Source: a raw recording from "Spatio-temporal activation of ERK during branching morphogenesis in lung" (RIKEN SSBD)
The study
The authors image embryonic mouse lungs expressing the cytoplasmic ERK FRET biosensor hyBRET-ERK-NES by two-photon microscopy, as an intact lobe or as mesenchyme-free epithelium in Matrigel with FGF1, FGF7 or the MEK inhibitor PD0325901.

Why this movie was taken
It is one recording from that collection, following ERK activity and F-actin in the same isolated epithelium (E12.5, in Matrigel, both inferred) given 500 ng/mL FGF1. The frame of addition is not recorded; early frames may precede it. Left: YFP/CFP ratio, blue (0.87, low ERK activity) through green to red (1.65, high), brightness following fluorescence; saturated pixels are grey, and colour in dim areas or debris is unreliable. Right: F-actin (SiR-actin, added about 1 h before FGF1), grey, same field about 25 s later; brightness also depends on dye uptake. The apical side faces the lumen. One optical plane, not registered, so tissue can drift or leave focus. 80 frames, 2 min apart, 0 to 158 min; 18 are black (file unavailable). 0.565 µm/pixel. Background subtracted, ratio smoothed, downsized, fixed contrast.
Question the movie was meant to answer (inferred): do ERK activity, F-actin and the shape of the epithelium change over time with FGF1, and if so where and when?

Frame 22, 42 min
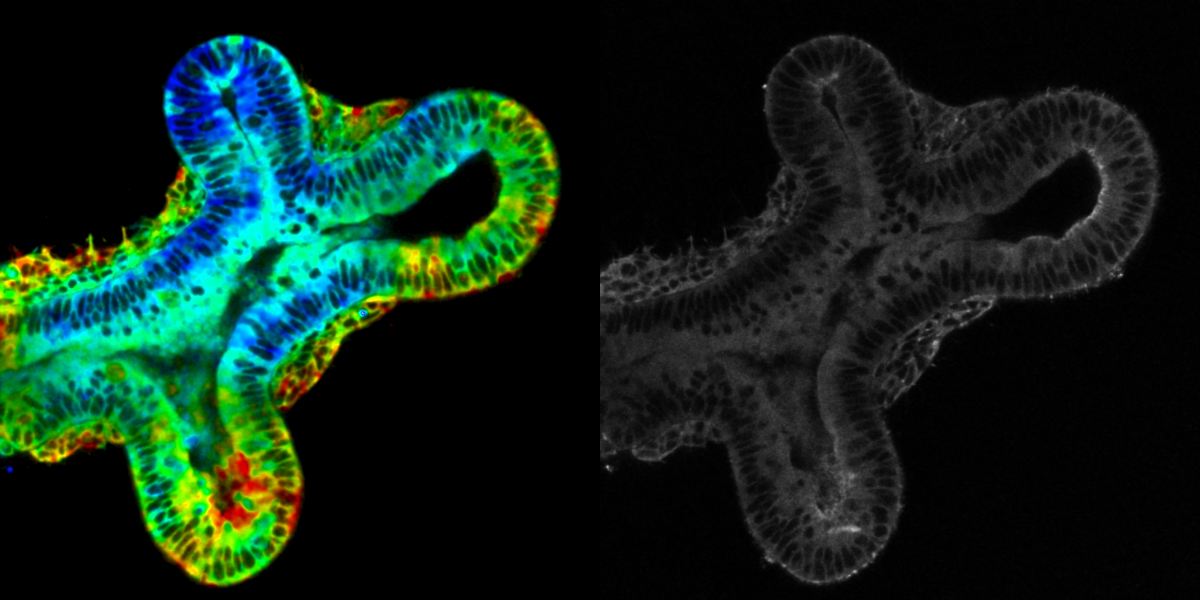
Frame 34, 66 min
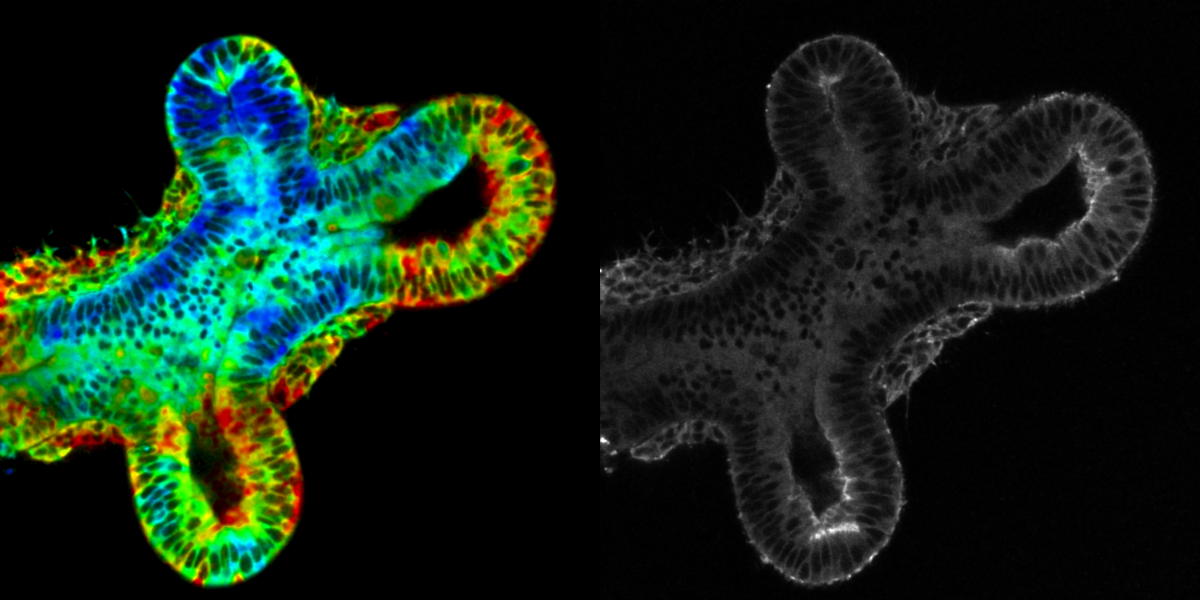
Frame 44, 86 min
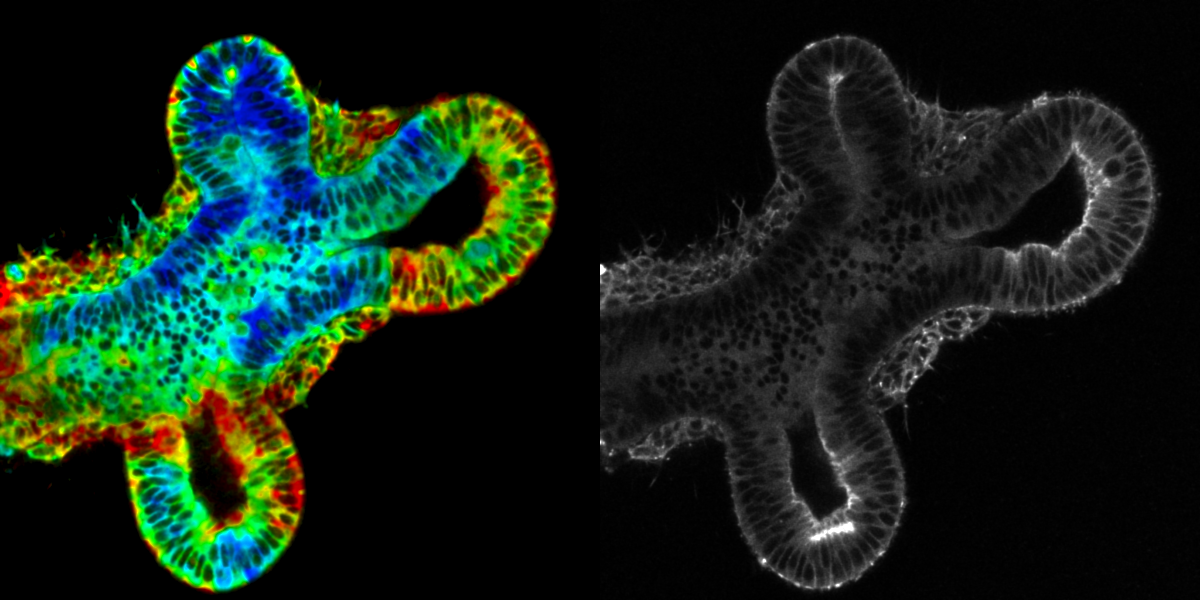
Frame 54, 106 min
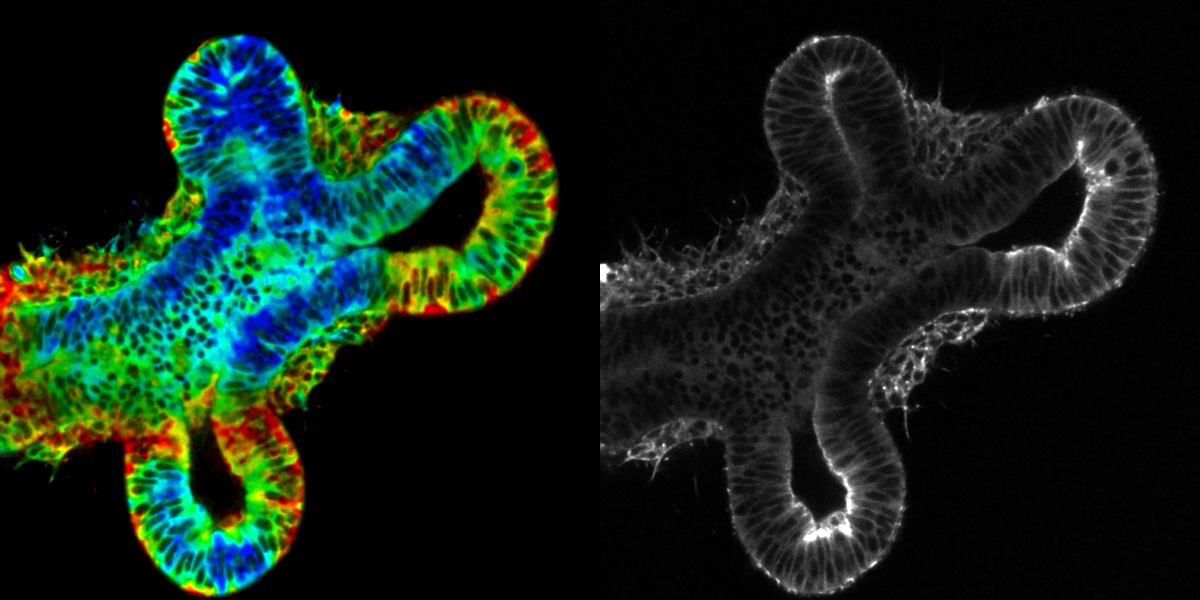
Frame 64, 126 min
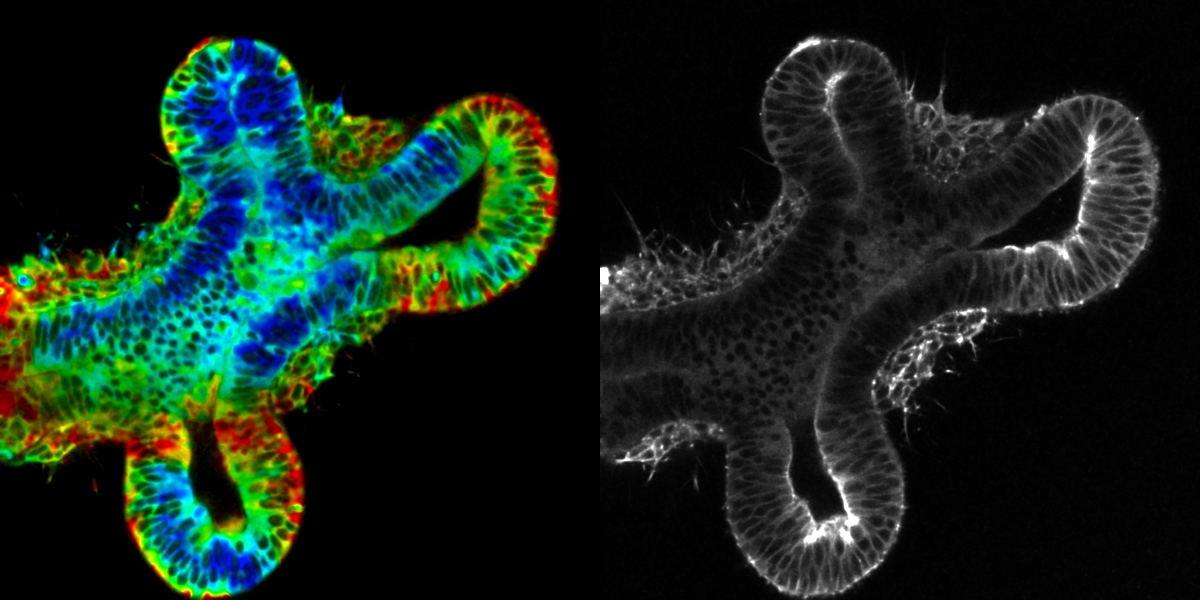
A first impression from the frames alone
A nearly stationary ERK border coincides with an F-actin border. Seen: from 42 min a step only a few cells wide separates high-ERK cells from low-ERK neighbours. It moves little for almost 2 h, and stronger apical and lateral F-actin develops on the high side. Known: free ligand diffusion or an advancing relay would normally be expected to move or blur a front. Inference: the step may be a competence boundary (tip versus stalk identity) or the shadow of the mesenchyme, which could limit both FGF1 and the actin dye. The lower bud's neck is high beside mesenchyme and the slit-lumen bud is low where bare, so shielding cannot explain every region.

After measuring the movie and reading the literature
Slowly creeping ERK border near leftover mesenchyme
In one lung bud given FGF1, a border a few cells wide separates signalling from quiet cells and begins level with the end of leftover connective tissue, but it creeps through the cells over two hours, and only one of six such tissue edges in this single explant shows so close a match.

What cannot be tested comes first. No ligand was imaged, no explant without mesenchyme and no FGF1 replicate was available, and the source paper could not be read. The cause of the border is therefore inference from one explant.

The border exists. On the lower flank of the wide bud, ERK rises from about 32-38 min; at 42 min a step from 1.06 to 1.39 spans 10 µm, level with the tip of the residual mesenchyme. A step is fitted in 44 of 44 usable later frames, median width 13.8 µm, within 10 µm of that edge in 43.

It is not stationary. In cell coordinates it shifts about 16-20 µm proximally. Six of six sampled bare positions respond by 38 min; five of seven initially covered ones respond later in order, at 54 to 150 min, and two never do. Four of the five turn on 1.4-4.5 µm inside the edge, having started 2-16 µm inside. A rigid line between competent and incompetent cells is excluded here; so is a strict shadow, since cells respond before they emerge.

Other edges speak against a general rule. A close match at onset occurs at 1 of 6 mesenchyme edges. The lower bud's right neck steps 5-16 µm under its mesenchyme; its left neck is graded; the upper flank keeps 20-40 µm of bare low epithelium; the bare slit bud has no step. A shallow gradient predates the response. Restricted access (about 40%) and tip/stalk competence (about 35%) thus remain close, and probably both contribute.

Actin is stronger on the high side on both flanks of the wide bud. Lateral actin lags ERK by tens of minutes, but a slight apical excess predates the response. Whether ERK drives it is untested.

Could processing have made this? It is one optical plane, with ratio smoothing, 28-pixel band averages and hue decoding; these broaden a step and cannot by themselves make one that appears with the ERK rise. Unregistered drift and the closing lumen could contribute to apparent creep, although in-plane tracking returns within 1.9 µm (p90); motion through the plane is not excluded. Clipping is low, and the MEK-inhibited movie shows the opposite offset beside mesenchyme. Missing frames blur onset times.

Nearest published result: FGF distribution positions an ERK boundary in lacrimal epithelium; high lung ERK in tips or protruded regions is also known. What remains is a live, slowly creeping example, and a caution that 'mesenchyme-free' explants may keep enough mesenchyme to shape ERK maps.

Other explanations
1. Tip/stalk competence, about 35%. For: baseline gradient; bare but silent slit bud and upper-flank cells. Against: lower-flank cells at 35-55 µm respond late, so a rigid, cell-fixed line is excluded there; a slowly changing or graded competence is not. Sox9/Sox2/FGFR2/Sprouty not stained.
2. Relay or slow spread between cells, about 12%. For: ordered proximal onset on the lower flank. Against: on the upper flank cells proximal to 65 µm never respond; the right-neck border is nearly still once sharp (y=381-392, 68-152 min).
3. Curvature, about 5%. For: r=0.71 over the wide bud's whole contour, 0.40 lower bud. Against: within bare epithelium r=-0.11 and -0.07 (0.32 in the slit bud); overall r2=0.04; coverage does only modestly better, r2=0.21.
4. Optical, focal or display artefact, about 5%: see full report.
5. Mesenchymal inhibitory signal or damage to denuded cells, about 3%: not separable. Residual mesenchyme sits at necks, where stalk identity also lies.
Actin: a dye shadow is unlikely from bright mesenchymal actin and near-equal basal-half signal before response, but the apical excess before response leaves a difference in geometry or dye access possible.

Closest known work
Nearest, PMC6546953 (opened): lacrimal epithelium near FGF beads; graded FGF sets an ERK1/2-active bud versus low stalk boundary. Same: ligand distribution can position an ERK boundary in explants. What is left here: a live border under bath FGF1 near a mesenchyme remnant, creeping across cells, with a nearby actin difference.
PMC11364422 (opened): mesenchyme-free E12.5 lung with ERK FRET and FGF10; ERK correlates with curvature (R2=0.41). Differs: measured after 18 h incubation, no onset or actin border; that relation is not seen within bare epithelium here.
PMC6156511 (opened): p-ERK higher in bud tips than cleft or middle cells; fixed tissue.
PMC10281517 (opened): FGF7 sustains ERK and columnar shape in human lung tip organoids; no border in the passages read.
PMC9536751 (abstract only): focal FGF10 induces budding.

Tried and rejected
Stationarity: rejected in cell coordinates on the lower flank. Strict shadow (cells respond only once uncovered): rejected, cells turn on 1.4-4.5 µm or 11 µm inside the edge. Curvature within bare epithelium: no relation in the two responding buds. Optical offset beside mesenchyme: opposite sign in the MEK-inhibited movie. Saturation: little clipping. Actin sigmoid fits on the tracked lower flank: at bounds, not used. Contours and mesenchyme ends in a check were hand-placed; checks found edges automatically.

